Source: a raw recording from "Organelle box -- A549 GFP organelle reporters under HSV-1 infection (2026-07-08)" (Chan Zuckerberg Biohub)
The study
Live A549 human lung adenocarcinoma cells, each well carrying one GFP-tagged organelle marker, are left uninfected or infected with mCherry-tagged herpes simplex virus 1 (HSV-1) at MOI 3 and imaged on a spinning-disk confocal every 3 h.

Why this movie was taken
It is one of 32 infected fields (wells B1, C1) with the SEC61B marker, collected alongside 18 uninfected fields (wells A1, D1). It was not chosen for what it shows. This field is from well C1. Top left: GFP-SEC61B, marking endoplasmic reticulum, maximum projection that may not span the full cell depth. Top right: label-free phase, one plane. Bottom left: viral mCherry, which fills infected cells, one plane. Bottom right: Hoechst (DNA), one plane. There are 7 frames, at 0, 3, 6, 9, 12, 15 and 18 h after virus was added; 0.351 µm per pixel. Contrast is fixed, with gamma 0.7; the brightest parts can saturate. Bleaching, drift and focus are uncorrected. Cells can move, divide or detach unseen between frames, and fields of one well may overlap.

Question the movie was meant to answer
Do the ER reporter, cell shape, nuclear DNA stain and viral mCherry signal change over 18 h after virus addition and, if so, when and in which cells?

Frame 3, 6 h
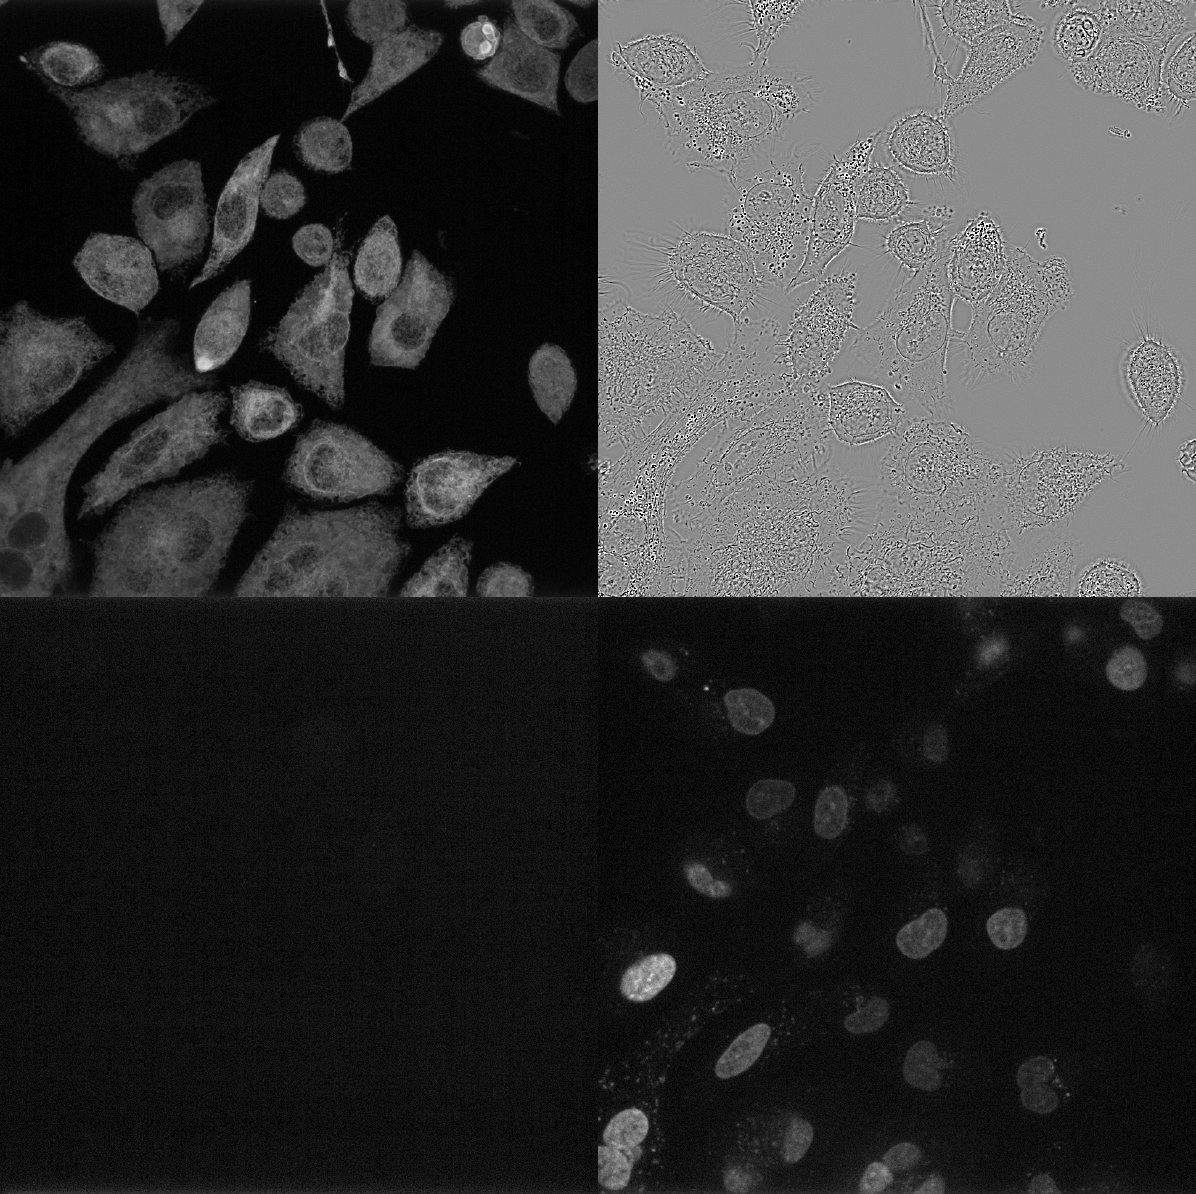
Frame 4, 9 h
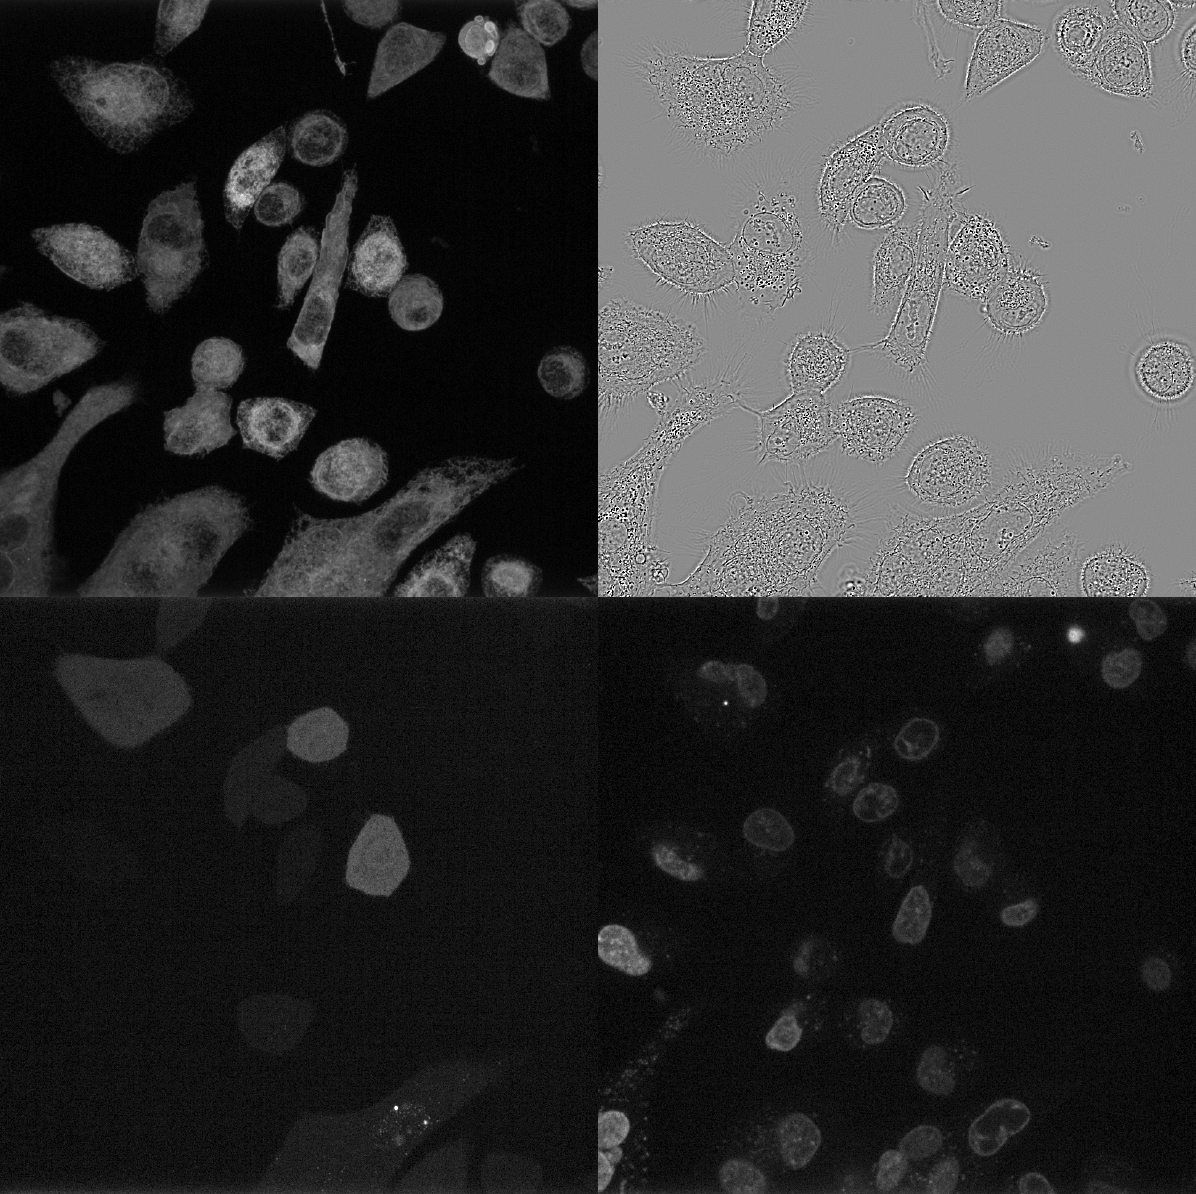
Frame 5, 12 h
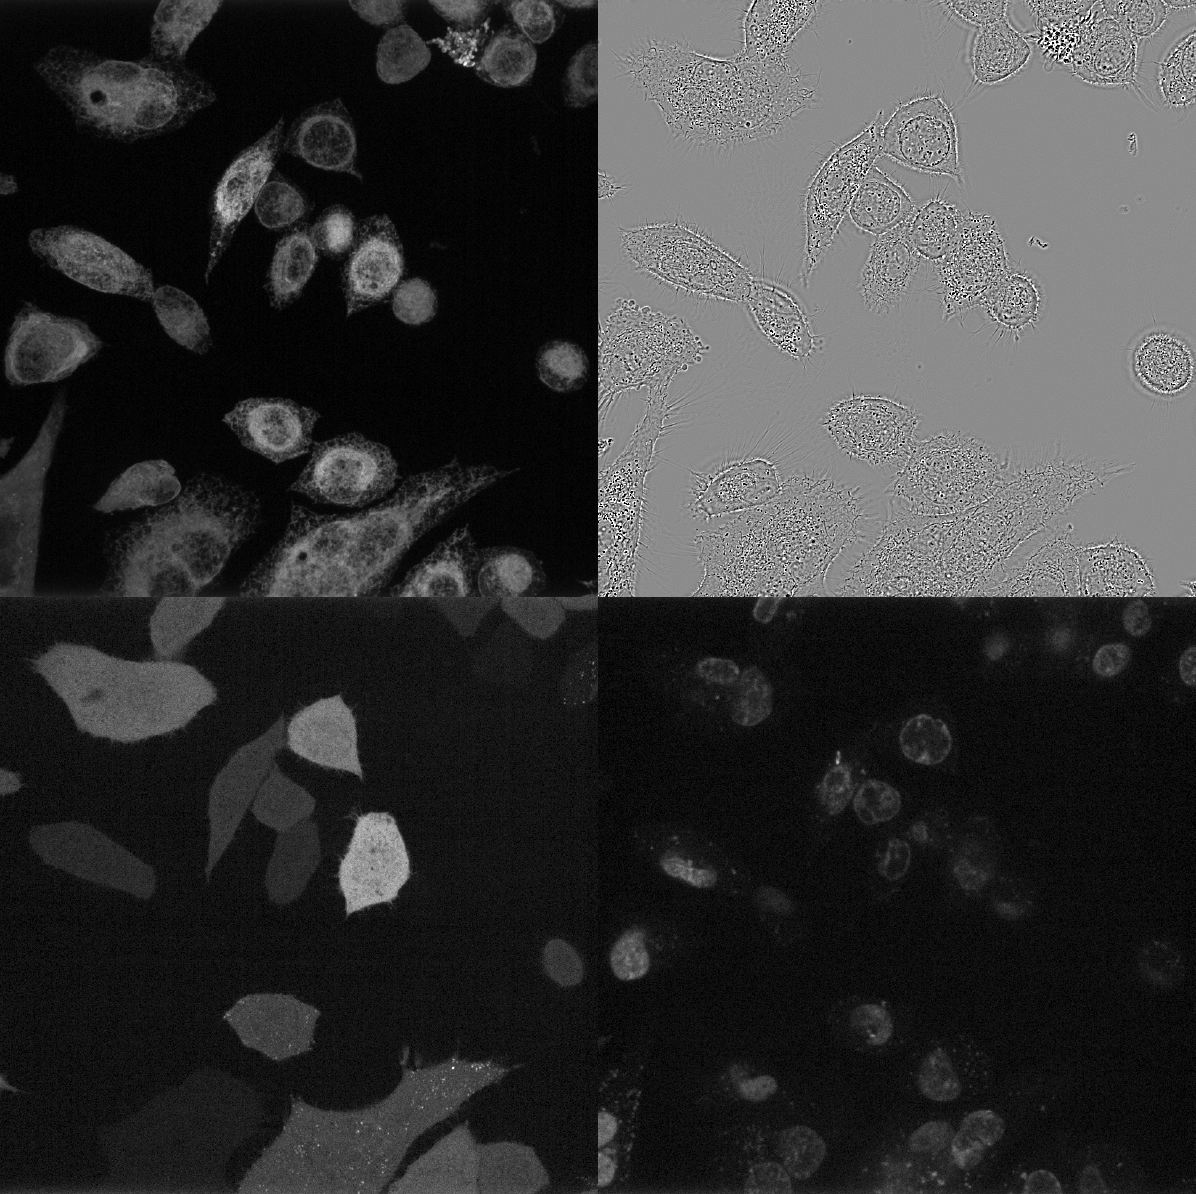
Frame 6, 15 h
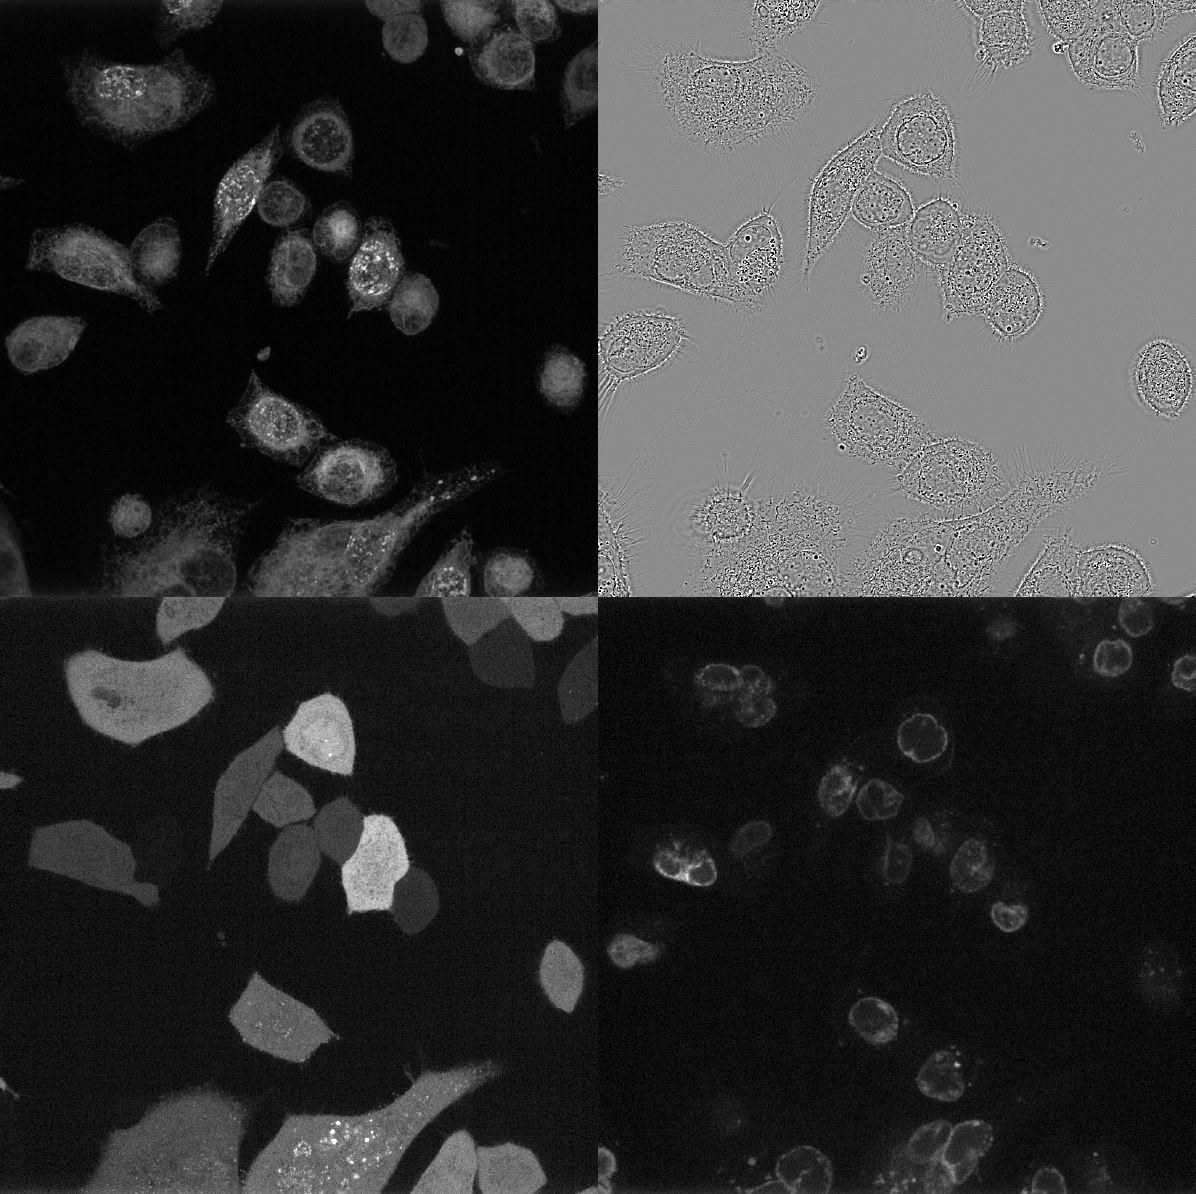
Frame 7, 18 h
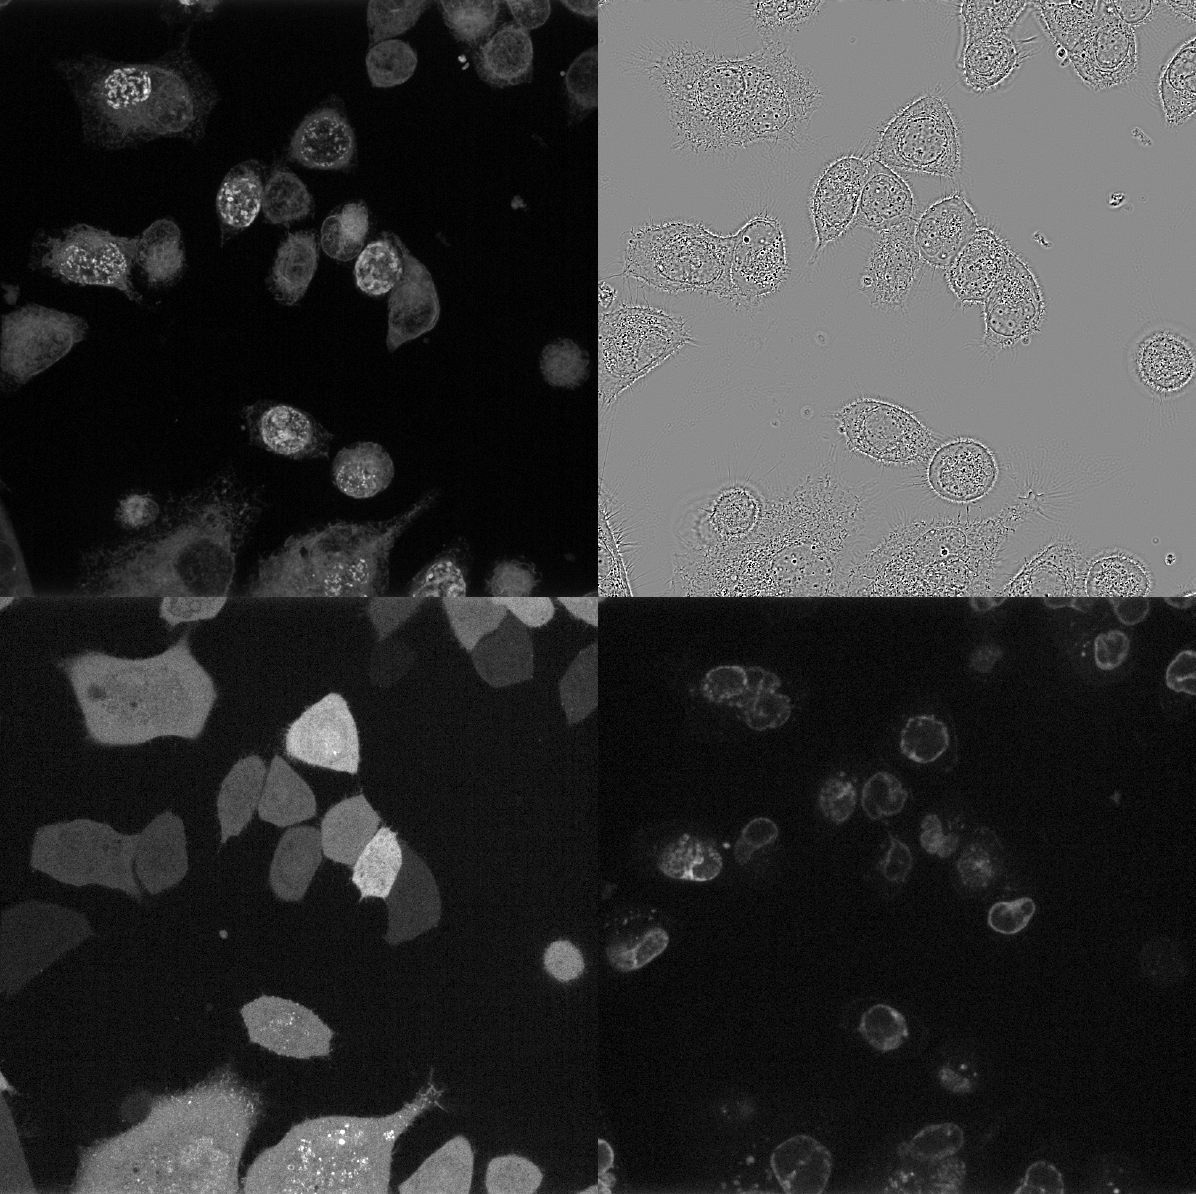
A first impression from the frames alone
Nuclei in one shared cytoplasm diverge: SEC61B clusters form over one nucleus and largely spare the others. In both multinucleated cells mCherry is even throughout, yet at 15-18 h bright SEC61B clusters lie mainly over one nucleus, apparently the one from the smaller partner. Hoechst rims are also uneven between nuclei at 9 h. If diffusible viral proteins set the pace, the nuclei should change together. The pattern suggests that nuclear stage depends on viral genomes or replication compartments local to each nucleus, or on the nucleus's own prior state. Two cells show it, which makes chance less likely. Fusion between 6 and 9 h is inferred from merged outlines and combined nuclei, because the merging fell between frames.

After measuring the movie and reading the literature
Nuclei in one herpes-infected cell change separately
In three herpes-infected cells with several nuclei in what looks like one shared cytoplasm, bright clumps of an endoplasmic reticulum marker appeared first over only one nucleus, and in one of the three a second nucleus followed about three hours later.

Herpes simplex virus replicates its DNA in the nucleus but makes its proteins in the cytoplasm. If shared proteins set the pace, nuclei in one cytoplasm should change together. In three of six multinucleated cells measured, they did not.

First, what could not be tested or went against the reading. There is no membrane marker, so fusion is inferred. Viral genomes and replication compartments are not imaged, so the cause is untested. Hoechst stage does not reliably predict which nucleus gains clusters: at the first cluster frame the clustered nucleus has the higher rim-to-core ratio in three of five cells and the lower in two. B1_9's two cells are within the variation of uninfected neighbours and C1_14 shows no difference.

At the upper left, two cells at 6 h share one outline at 9 h with level mCherry. SEC61B is a smooth network at 12 h. By 15 h clusters stud the nucleus followed from the smaller partner, with a relative spot score of 1.14 against 0.36 and 0.41; no uninfected nucleus exceeds 0.84. At 18 h all 648 bright-spot pixels lie at that nucleus. The lower cell is similar but weaker, and which nucleus carries the clusters at 18 h is uncertain. In B1_1 clusters cover one nucleus at 12 h (1.93 against 0.54) and its neighbour at 15 h; by 18 h the two are equal in height. Divergence there is a lag that closes.

Could ordinary variation do this? Neighbouring uninfected nuclei differ twofold in this score in 5% of pairs at 15 h and none at 18 h, and neighbouring infected nuclei in 14% and 7%. The upper-left and B1_1 ratios, 2.8 and 3.6, lie beyond the 95% level of both groups. Saturation is negligible. The maximum projection would combine clusters from different depths rather than separate nuclei, but clusters outside the stack could be missed.

The modest conclusion is that at least one step of the late ER change is local to each nucleus. It could be the number or timing of viral genomes, carried in from parent cells that were out of step; separate HSV-1-infected cells differ by more than 3 h in reporter onset. It could equally be host-nucleus state or local shape. Clusters may be nuclear-membrane folds or herniations like those described mainly in viral mutants, or ER-protein enrichment at the envelope; none is shown.

The record has no paper. Ten searches of open papers found no comparison of ER change between nuclei in one HSV-1 syncytium. Dense imaging with a membrane marker, then ICP8, capsid and lamin staining in stacks, would decide fusion and cause.

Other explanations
1. Cluster formation depends on local geometry (nuclear shape, height, nearness to ER), not viral stage: not excluded; supported by clusters and Hoechst rim separating in B1_1 and the lower cell. About 20%.
2. Host-nucleus state (ploidy, cell cycle, lamina): compatible with asynchrony and inseparable from viral genome load here; B in B1_9 centre has Hoechst 0.505 versus 0.076 at 9 h, and stays spared.
3. Overlapping unfused cells: one outline and level mCherry argue against it in the main cells; no membrane marker. About 10%.
4. Projection or depth: GFP is a maximum projection that may miss part of the cell; a maximum over depth would merge, not create, a difference if the stack is complete, but clusters outside the stack could be missed. About 5-10%.
5. Ordinary differences between any two nuclei: neighbouring uninfected pairs reach a relative ratio of 2 in 5% (15 h) and 0% (18 h); neighbouring infected pairs, mostly separate cells, in 14% and 7%. This explains B1_9 and C1_14, not upper-left or B1_1.
6. Saturation and display: 0-4 saturated ER pixels in the nuclei checked; nuclei compared within a frame.

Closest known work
NEAREST OPENED: PMC5671993 (passages read): HSV-1 expressing mCherry; onset differs between separate cells by more than 3 h. Same: asynchrony of similar size. Differs: separate cells and reporter onset; the passages read show no fused cells or ER marker. Left as new: asynchrony of a late SEC61B change between nuclei of one cytoplasm, in three cells.
PMC6406291 (opened): ER protein VAPB enriches at the nuclear envelope in HSV-1 infection (NE:ER 1.18 to 1.80 by 16 h); rim, other protein, not compared between nuclei of a cell in the passages read.
PMC8706699 and PMC6681629, opened: nuclear-membrane herniations or folds with virions, mainly in mutants lacking US3 or gB/gH; a possible identity of the clusters.
PMC6080407 (opened): ER and nuclear-envelope continuity by electron microscopy; no per-nucleus timing in the passages read.
PMC8537622 (opened): review of herpesvirus syncytia; no asynchrony in the passages found.
PMC6570482 and PMC5138200 (abstracts only): HSV-1 cell-to-cell heterogeneity and limited genomes starting expression per cell.
PMC5378911 and PMC6832731 (abstracts only): chromatin margination during HSV-1 infection.

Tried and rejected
Automatic segmentation merged touching nuclei, so ellipses were placed by hand, checked on overlays and jittered.
A spot-density search made without looking at nuclei was not specific: uninfected fields gave more sites (19-65 per frame) than infected (2-18), because bright ER texture exceeds an absolute threshold. It served only to list candidates; viewing its infected tiles at 15 and 18 h showed no clear fused cell with clusters first appearing on two nuclei together, but this was not blind.
A bright binucleate B1_9 cell has matching sister nuclei (relative 0.47/0.58), within the uninfected range, so it is a no-cluster control, not a synchronous case.
The pixel-fraction measure is unreliable over dim nuclei (3.0% over an unclustered C1_14 nucleus) and does not support C1_14 left (0%) or strongly support B1_9 centre (0.3% versus 0%) or lower at 15 h (0.5% versus 0%). B1_9 top right was dropped as separate cells. Clusters filling chromatin gaps: correlations only -0.23 to -0.03. My first draft wrongly said the clustered B1_9 top nucleus had the poorer rim; it has the higher one (0.91/0.85 at 15 h, 1.40/0.75 at 18 h).

